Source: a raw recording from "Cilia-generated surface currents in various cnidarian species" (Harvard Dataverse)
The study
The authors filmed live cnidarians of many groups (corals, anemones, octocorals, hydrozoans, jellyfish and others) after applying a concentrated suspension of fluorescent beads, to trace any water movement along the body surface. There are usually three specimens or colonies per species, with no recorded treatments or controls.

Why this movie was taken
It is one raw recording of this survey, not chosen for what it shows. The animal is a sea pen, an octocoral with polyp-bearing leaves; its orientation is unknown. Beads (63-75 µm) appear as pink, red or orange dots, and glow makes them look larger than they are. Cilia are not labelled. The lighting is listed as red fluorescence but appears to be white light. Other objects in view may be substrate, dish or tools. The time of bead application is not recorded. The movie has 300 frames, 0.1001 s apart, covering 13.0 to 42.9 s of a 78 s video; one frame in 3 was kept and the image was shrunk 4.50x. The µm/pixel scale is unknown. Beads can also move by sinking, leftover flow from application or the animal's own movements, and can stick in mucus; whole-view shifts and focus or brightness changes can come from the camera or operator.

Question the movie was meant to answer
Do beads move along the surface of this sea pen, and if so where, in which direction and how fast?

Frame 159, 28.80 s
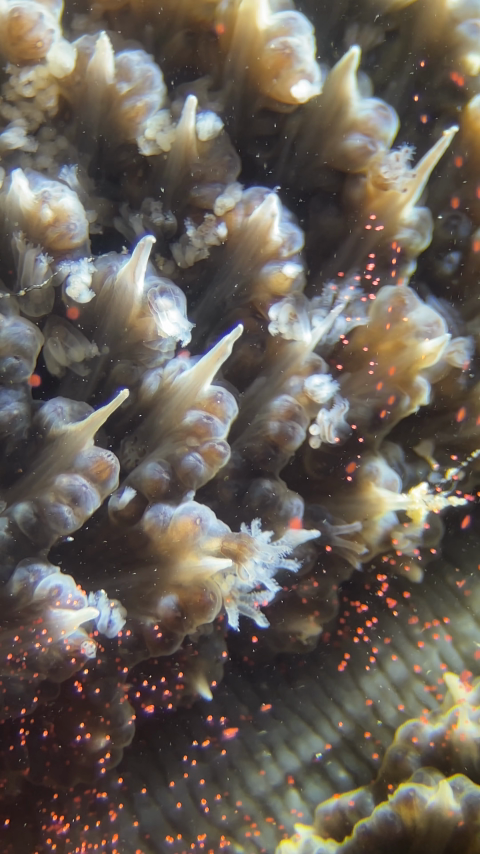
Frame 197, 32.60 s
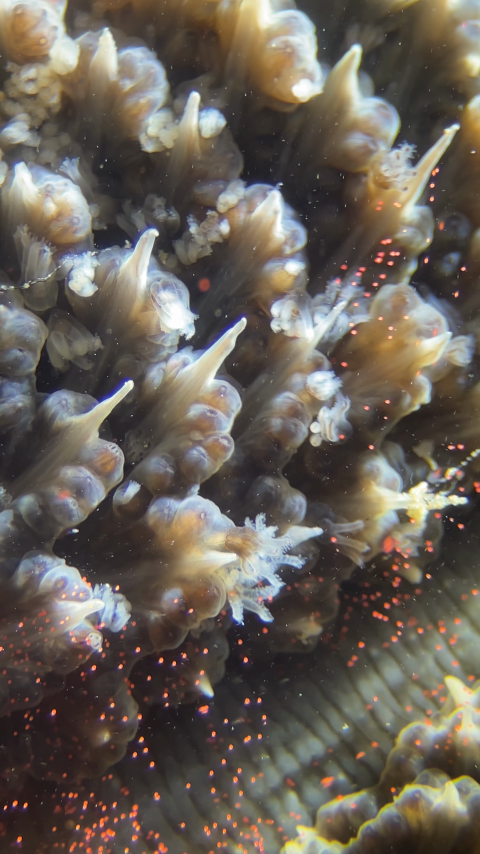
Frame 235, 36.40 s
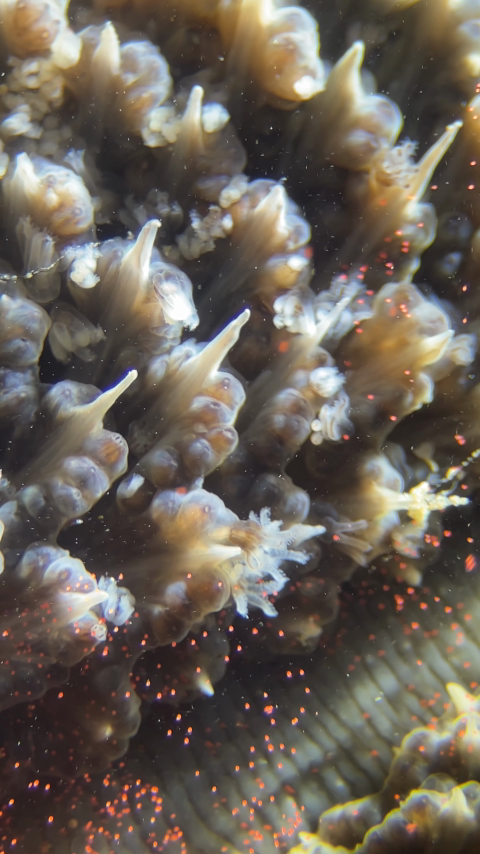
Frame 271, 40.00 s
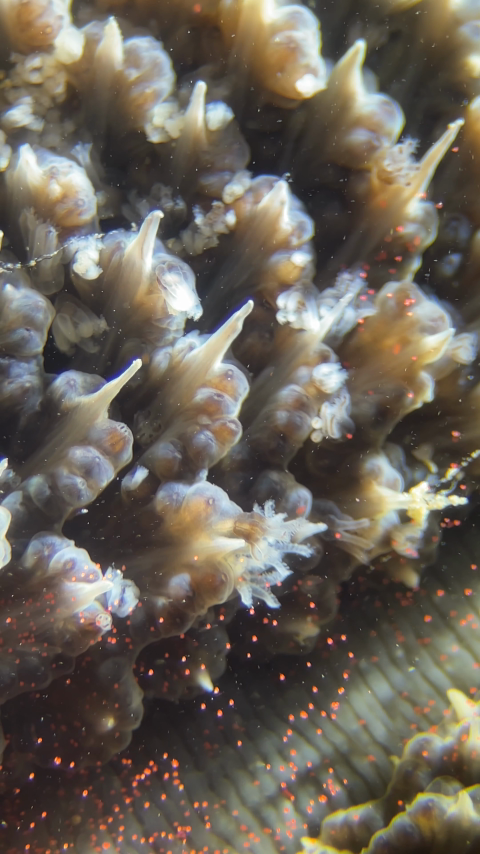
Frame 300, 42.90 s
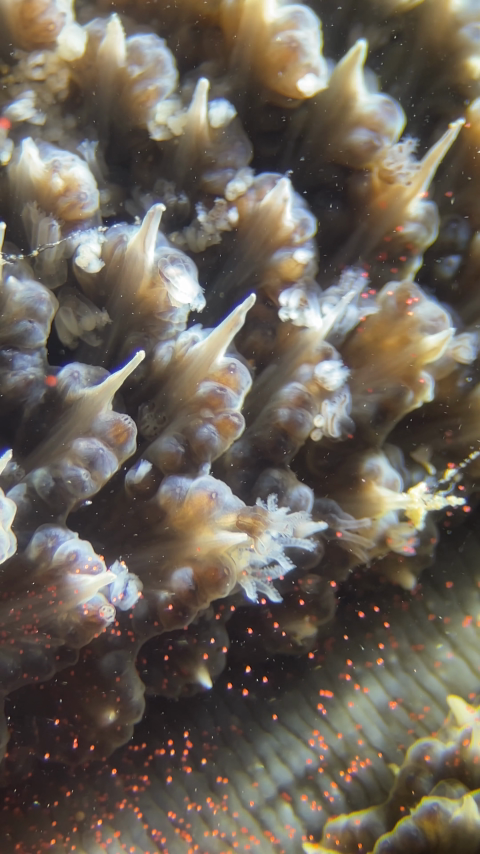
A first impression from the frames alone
Leaf displacement is graded from part to part and reverses across the trough. Seen: the spine beside the bunched polyp travels farthest up the colony, the faint spine on the lobe below travels less, the small spine next to the trough less again, and the neighbouring leaf moves the opposite way. Motion is smooth and faster after about 29 s. A pure image slide cannot do this. Established: sea pens change shape with muscle and water pressure in shared canals. Inference: the leaf may be rotating or unfolding about a hinge near the trough, perhaps re-expanding after handling. Rigid tilt with depth-dependent parallax could also give a smooth gradient.

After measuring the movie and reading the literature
Sea pen leaves shift apart, changing shape
Over 29 seconds of film, the visible leaves on the two sides of a groove on one live sea pen drew steadily apart at uneven speeds, and no single tilt of a stiff body that we fitted explained it, although what drove the movement is not shown.

What drives this movement cannot be tested here: there is no relaxed animal, second camera angle or fixed marker. What can be tested is whether the animal moves as one stiff object, and it does not.

The graded displacement the first reader saw is there: 29 px at the spine beside the bunched polyp, 26 on the lobe (weakly tracked), 11.5 at the trough. Three details were wrong. Spines farther left travel more, 33-41 px. The neighbouring leaf moves at about 88 degrees to the polyp leaf, so it is opposed only across the trough. And motion begins by frame 7, not frame 161. All 73 of 73 leaf-side tracks moved away from the neighbouring-leaf landmark. The gap at the polyp widened from 274 to 325 px. After 29 s, 71 of 80 tracks sped up by more than 20%; 7 of 80, all at the right edge, slowed.

The reader's refutation test was one rigid rotation explaining every landmark. Under a perspective rigid fit with free depths, 62 of 80 automatic tracks missed by more than 0.7 px, and 84 of 98 did once the neighbouring leaf was included; synthetic rigid data gave 0 of 80 and 0 of 98. Median tracking error is 0.22 px.

Several results pull the other way. A tilt alone cuts the residual from 20 to 5 px, so tilting or rolling is probably part of it. The 27 px misfit first seen on the neighbouring leaf fell to 9.9 or 1.2 px with more landmarks or weight, the error moving elsewhere; it is one leaf, and its 12 landmarks overlap. Refraction and lens distortion were not modelled. Shrinking and frame averaging cannot make parts move in different directions, but the 30 s excerpt may show only part of a cycle.

Why it moves is inference. The pipette jolts the tissue in frame 2; simple recoil should fade, as at the right edge, whereas most parts accelerate later. Slow active change is slightly favoured over passive slumping. Re-expansion is not shown: patch areas both shrink and grow, and no hinge was located.

Of two other specimens, one is clearly non-rigid (49 of 51 tracks), the other mainly near-rigid (25 of 99). Opening across a trough was seen in this specimen only.

The source paper, PMC13111671, reports no such motion in the passages read. The nearest opened paper, PMC6567336, already says living sea pens change size with water content. This is a measured case of an ordinary ability. Its use is practical: the surface under the beads moves up to about 3 px/s, so bead tracks need correcting.

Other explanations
1. Image slide, zoom or in-plane rotation: 15.4 px rms remains after the best 2D affine. <2%.
2. One rigid 3D tilt of colony or camera: accounts for much of the motion, but 84 of 98 tracks miss it vs 0 of 98 synthetic. Sole cause 5%; contributor about 70%.
3. Elastic recoil after the pipette jet (frame 2 jolt): fits the 7 of 80 slowing right-edge tracks, not the 71 of 80 that speed up some 15-30 s later. Main cause 15%.
4. Passive slumping or rolling of a flexible colony: can be non-rigid and accelerate; not excluded. 25-30%.
5. Tracking, focus, refraction or lens distortion: residuals exceed tracking error several-fold and the opening is visible by eye, but water-surface refraction and lens distortion were not modelled, and tracking error is larger in the quarter of tracks discarded. 4%.
6. Excerpting or shrinking: 4.5x shrink and one frame in 3 limit precision but cannot create different directions in different parts; nine-frame median averaging smooths about 0.9 s, far shorter than the motion. The 30 s excerpt, chosen for a steady view, hides the start and end, so 'accelerating' may be one part of a cycle.

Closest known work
Nearest opened: PMC6567336 (Pennatula rubra; keyword passages). Same: living sea pens hold a highly variable quantity of seawater that drives contraction and considerably changes their size (citing Chimienti et al. 2018, not read). Differs: another species, whole-colony size, no landmark tracking. Left as new: only the measured, uneven separation of leaves in Pteroeides over 29 s.
PMC13111671 (opened, source): same recordings; general octocoral motility and no surface flow; no measurement of leaf motion in passages read.
PMC13245900 (opened, Pennatula phosphorea): mechanical stimulation leads to polyp retraction, muscular contraction and light waves; fast retraction, not slow leaf separation.
PMC3146507 (opened): anatomy, siphonozooids for water circulation.
PMC13282165 (abstract only): unusual leaf morphology, no motion.
Search covers open papers by title and abstract only.

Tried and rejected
Fixed-window tracking hit its 26 px search limit and gave false late values; replaced by sequential tracking with forward-backward checks. Two-view fundamental-matrix fits left 1.5-3.2 px rms but included poorer tracks; not used. The 27 px misfit of the neighbouring leaf is withdrawn as evidence because it depended on weighting. My earlier statement that leaf patches shrink is narrowed: ratios are mixed. Of the neighbouring-leaf grid points, 40 of 51 failed the checks. First run of the final test crashed at its synthetic control and was rerun. Fitted depths are not read as anatomy, because depth sign is ambiguous.

